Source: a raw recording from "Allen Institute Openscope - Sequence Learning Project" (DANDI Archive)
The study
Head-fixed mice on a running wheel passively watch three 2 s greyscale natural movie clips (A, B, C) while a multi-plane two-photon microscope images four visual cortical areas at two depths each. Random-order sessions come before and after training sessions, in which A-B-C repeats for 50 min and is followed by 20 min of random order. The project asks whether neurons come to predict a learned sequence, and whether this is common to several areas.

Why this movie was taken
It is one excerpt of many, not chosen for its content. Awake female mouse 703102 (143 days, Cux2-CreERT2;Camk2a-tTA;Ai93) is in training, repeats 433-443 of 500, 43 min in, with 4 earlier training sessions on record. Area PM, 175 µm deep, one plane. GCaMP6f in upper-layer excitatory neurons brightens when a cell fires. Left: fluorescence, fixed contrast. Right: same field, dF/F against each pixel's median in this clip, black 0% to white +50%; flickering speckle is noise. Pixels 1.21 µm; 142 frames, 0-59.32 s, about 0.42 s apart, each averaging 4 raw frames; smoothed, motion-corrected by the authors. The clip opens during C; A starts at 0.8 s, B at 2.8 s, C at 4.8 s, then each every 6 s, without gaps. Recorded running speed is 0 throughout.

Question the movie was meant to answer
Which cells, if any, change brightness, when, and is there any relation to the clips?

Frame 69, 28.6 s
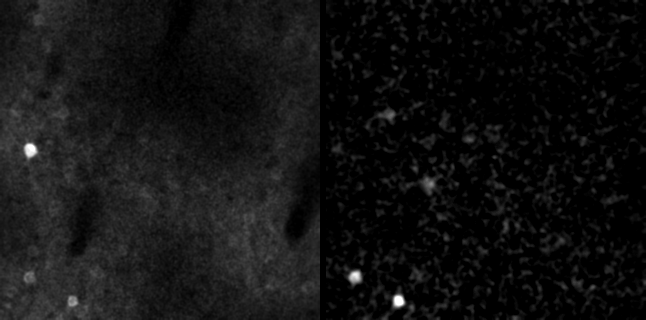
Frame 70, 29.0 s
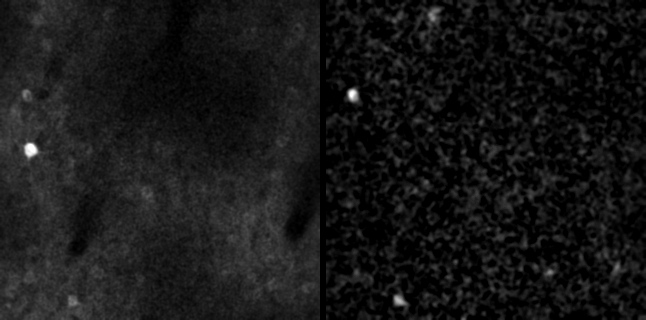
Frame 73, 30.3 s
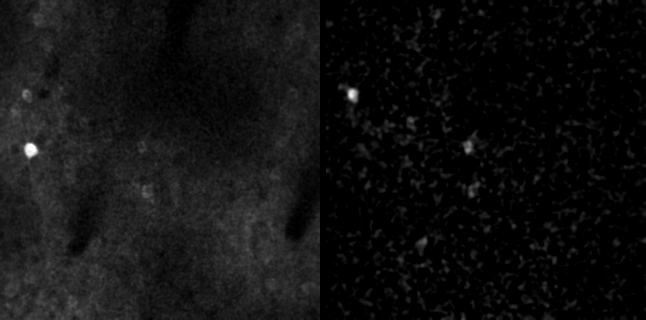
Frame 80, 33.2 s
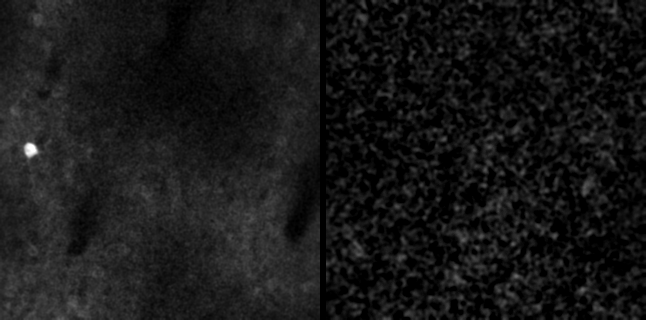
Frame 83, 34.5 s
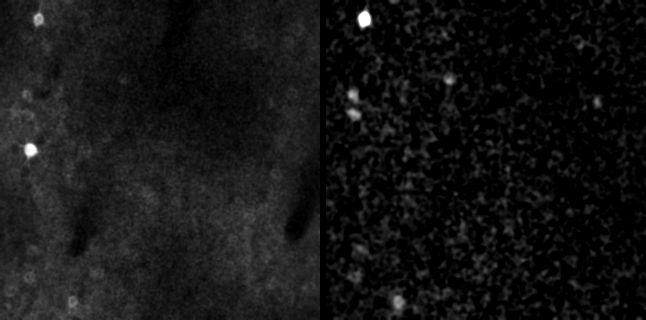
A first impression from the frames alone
C-locked neuron seems to alternate strong and weak on successive presentations. Frames and notes: the ring cell is very strong at 23.6 s, briefer at 29.4 s, saturated and prolonged at 35.3 s, weak at 41.2 s, saturated at 47.5 s, nearly absent at 53.4 s and saturated at 59.3 s. Its latency after C onset stays near 0.3-0.6 s. Inference: this is a strong-weak pattern with a 12 s period, not just random gain. Possible causes are adaptation that outlasts one 6 s cycle (a strong burst suppresses the next), or a slow arousal or vasomotor rhythm of about 12 s sampled every 6 s. The earlier cycles do not alternate clearly and the run is short, so chance is a real alternative. The notes report variable gain but not this order.

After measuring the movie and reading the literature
Neuron's strong-weak alternation probably chance gain variation
One neuron in a mouse's visual cortex answers the same two-second film clip strongly and weakly in turn for nearly a minute, but it is one cell among many in a short excerpt, and ordinary variation, perhaps linked to tiny movements, explains it better than a memory of the last showing.

What could not be tested comes first. Eleven of 500 presentations are in this excerpt, without pupil or gaze, so the decisive test (successive responses over all repeats) cannot be run. The one movement test possible came out against a memory inside the cell.

What is seen: a ring-shaped neuron in the posteromedial visual area of a mouse on a still wheel fires to clip C at fixed timing. From 28.8 s its C peaks are 0.44, 1.05, 0.24, 0.73, 0.08 and 0.65 dF/F. Peak frames are unreliable, because averaging and frame phase alone can change them by up to about 60%; integrals change 1-2%. By integral, 9 of 9 complete presentations go low, high, low (7 of 7 reversals, p 0.044; lag-1 -0.58, p 0.037); by peak only 5 of 7. Projection is not involved (one plane), and saturation, focus and global brightness do not explain it. Excerpting can: an alternating run of nine turns up by chance in about one cell in 23.

Counting cells supports chance. One of 12 locked ROIs here alternates fully (probability of at least one, 0.35), and 2 of 43 in four training movies, about 1.7 expected. In a cleaner set of 34, mean lag-1 is -0.07 against -0.11 expected, although 4 individual ROIs reach p < 0.05 where 1.7 are expected.

The same neuron was recognised on other days by position and neighbours (identity inferred). A week earlier it leaned the same way (lag-1 -0.35 to -0.57, p 0.04-0.22), and the two training sessions combine to p 0.021, the best evidence against chance. In random order six days later it did not alternate (lag-1 +0.34), and strong responses followed strong ones after 4 s. Exhaustion lasting over 6 s predicts otherwise, and in V1 with gratings history beyond 2 s has no effect.

A second account gained ground on rechecking. The field shifts by about 0.05 px during C, seen in regions away from the cell, and the shift also alternates. Removing one axis leaves no alternation (residual lag-1 0.02). Small movements or arousal may set the gain. Yet the link is not significant after correction (p 0.13), reverses about 2 s before C, and is absent in the earlier session.

I commit to ordinary gain variation in a chance order (62%), with movement or state next (25%) and true carry-over at 11%. The adaptation and vasomotor ideas are not supported; cause is untested. The nearest opened work is PMC8397750, which describes stable timing with variable gain; only the order would be new, for this one cell.

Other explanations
1) Small movement, arousal or gaze change that happens to fluctuate near 12 s and sets the gain, about 25%. For: the sub-pixel field shift during C (about 0.05 px), measured away from the cell and agreeing between three regions, alternates too (lag-1 -0.65, 5-6 reversals) and correlates with amplitude (rho 0.73, 0.87); regressing out one axis removes 73% of the variance and the alternation (residual lag-1 0.02, p 0.68), the other leaves -0.29, p 0.27. About 2 s before C the sign reverses (rho -0.80, -0.85). Against: familywise p over the scanned windows 0.13; no relation in rec_16015726 (familywise p 0.77); only 8-9% of shift power lies near 12 s; locked neighbours do not covary significantly (|rho| up to 0.57, all p at least 0.11). Mean activity of the other cells 2-4 s before C correlates negatively with amplitude (rho -0.67, p 0.05, one of three windows, uncorrected). Too small to move the cell out of its ROI, so a direct optical effect is unlikely (inference). Pupil and gaze are not available.
2) Cell-specific carry-over beyond 6 s (a strong burst suppresses the next), about 11%. For: negative lag-1 in both fixed-order sessions. Against: random session; V1 gratings study with no influence beyond 2 s.
3) Vasomotor rhythm, about 1%. Vessel dark area does not follow amplitude (p 0.19-0.77), 0.2-2.9% of its variance near 12 s.
4) Aliasing, saturation, focus drift, about 1%.

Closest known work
Nearest opened: PMC8397750 (passages). Two-photon imaging of mouse V1 L2/3 with repeated natural movie; brief episodes with stable timing and variable gain, high trial-to-trial variability. Same: fixed timing, variable gain, cells followed over days. Differs: V1 not PM, main interest week to week; the passages read do not test successive-trial order.
PMC10724159 (passages): adaptation in mouse V1; stimuli more than 2 s back have no influence. Differs: gratings, V1, fast sequences; it speaks against 6 s carry-over.
Not opened, openings seen only: PMC9020820, movie responses in mouse dLGN with behavioural state; PMC13082715, locomotion modulates responses to specific stimuli; PMC10849505, multi-day sequence learning in V1.
Left as new: one PM cell's low-high order over 9 presentations, not established as more than chance.

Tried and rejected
Rejected: display saturation, repeated frames (1), aliasing (12), global brightness (12), image correlation and baseline (13), vessel rhythm (24), shared gain with other C-phase cells in this field (10, 12).
Not settled: movement. Running in rec_16015726: rho -0.53, p 0.14; after regression lag-1 -0.51, p 0.07, reversals drop to 4 of 7. One of six other ROIs there covaried with the cell (rho 0.70, p 0.04), close by and possibly contaminated; others -0.58 to 0.07. Control positions transferred between sessions showed no consistent alternation, but their identity was not verified.
The 43 ROIs include poor ones (two or three with near-zero mean response) and count the tracked cell in both training sessions; a check repeats the count on 34. Image correlation at C is unrelated to amplitude (rho 0.20), sharpness weakly related (rho 0.48, p 0.19).

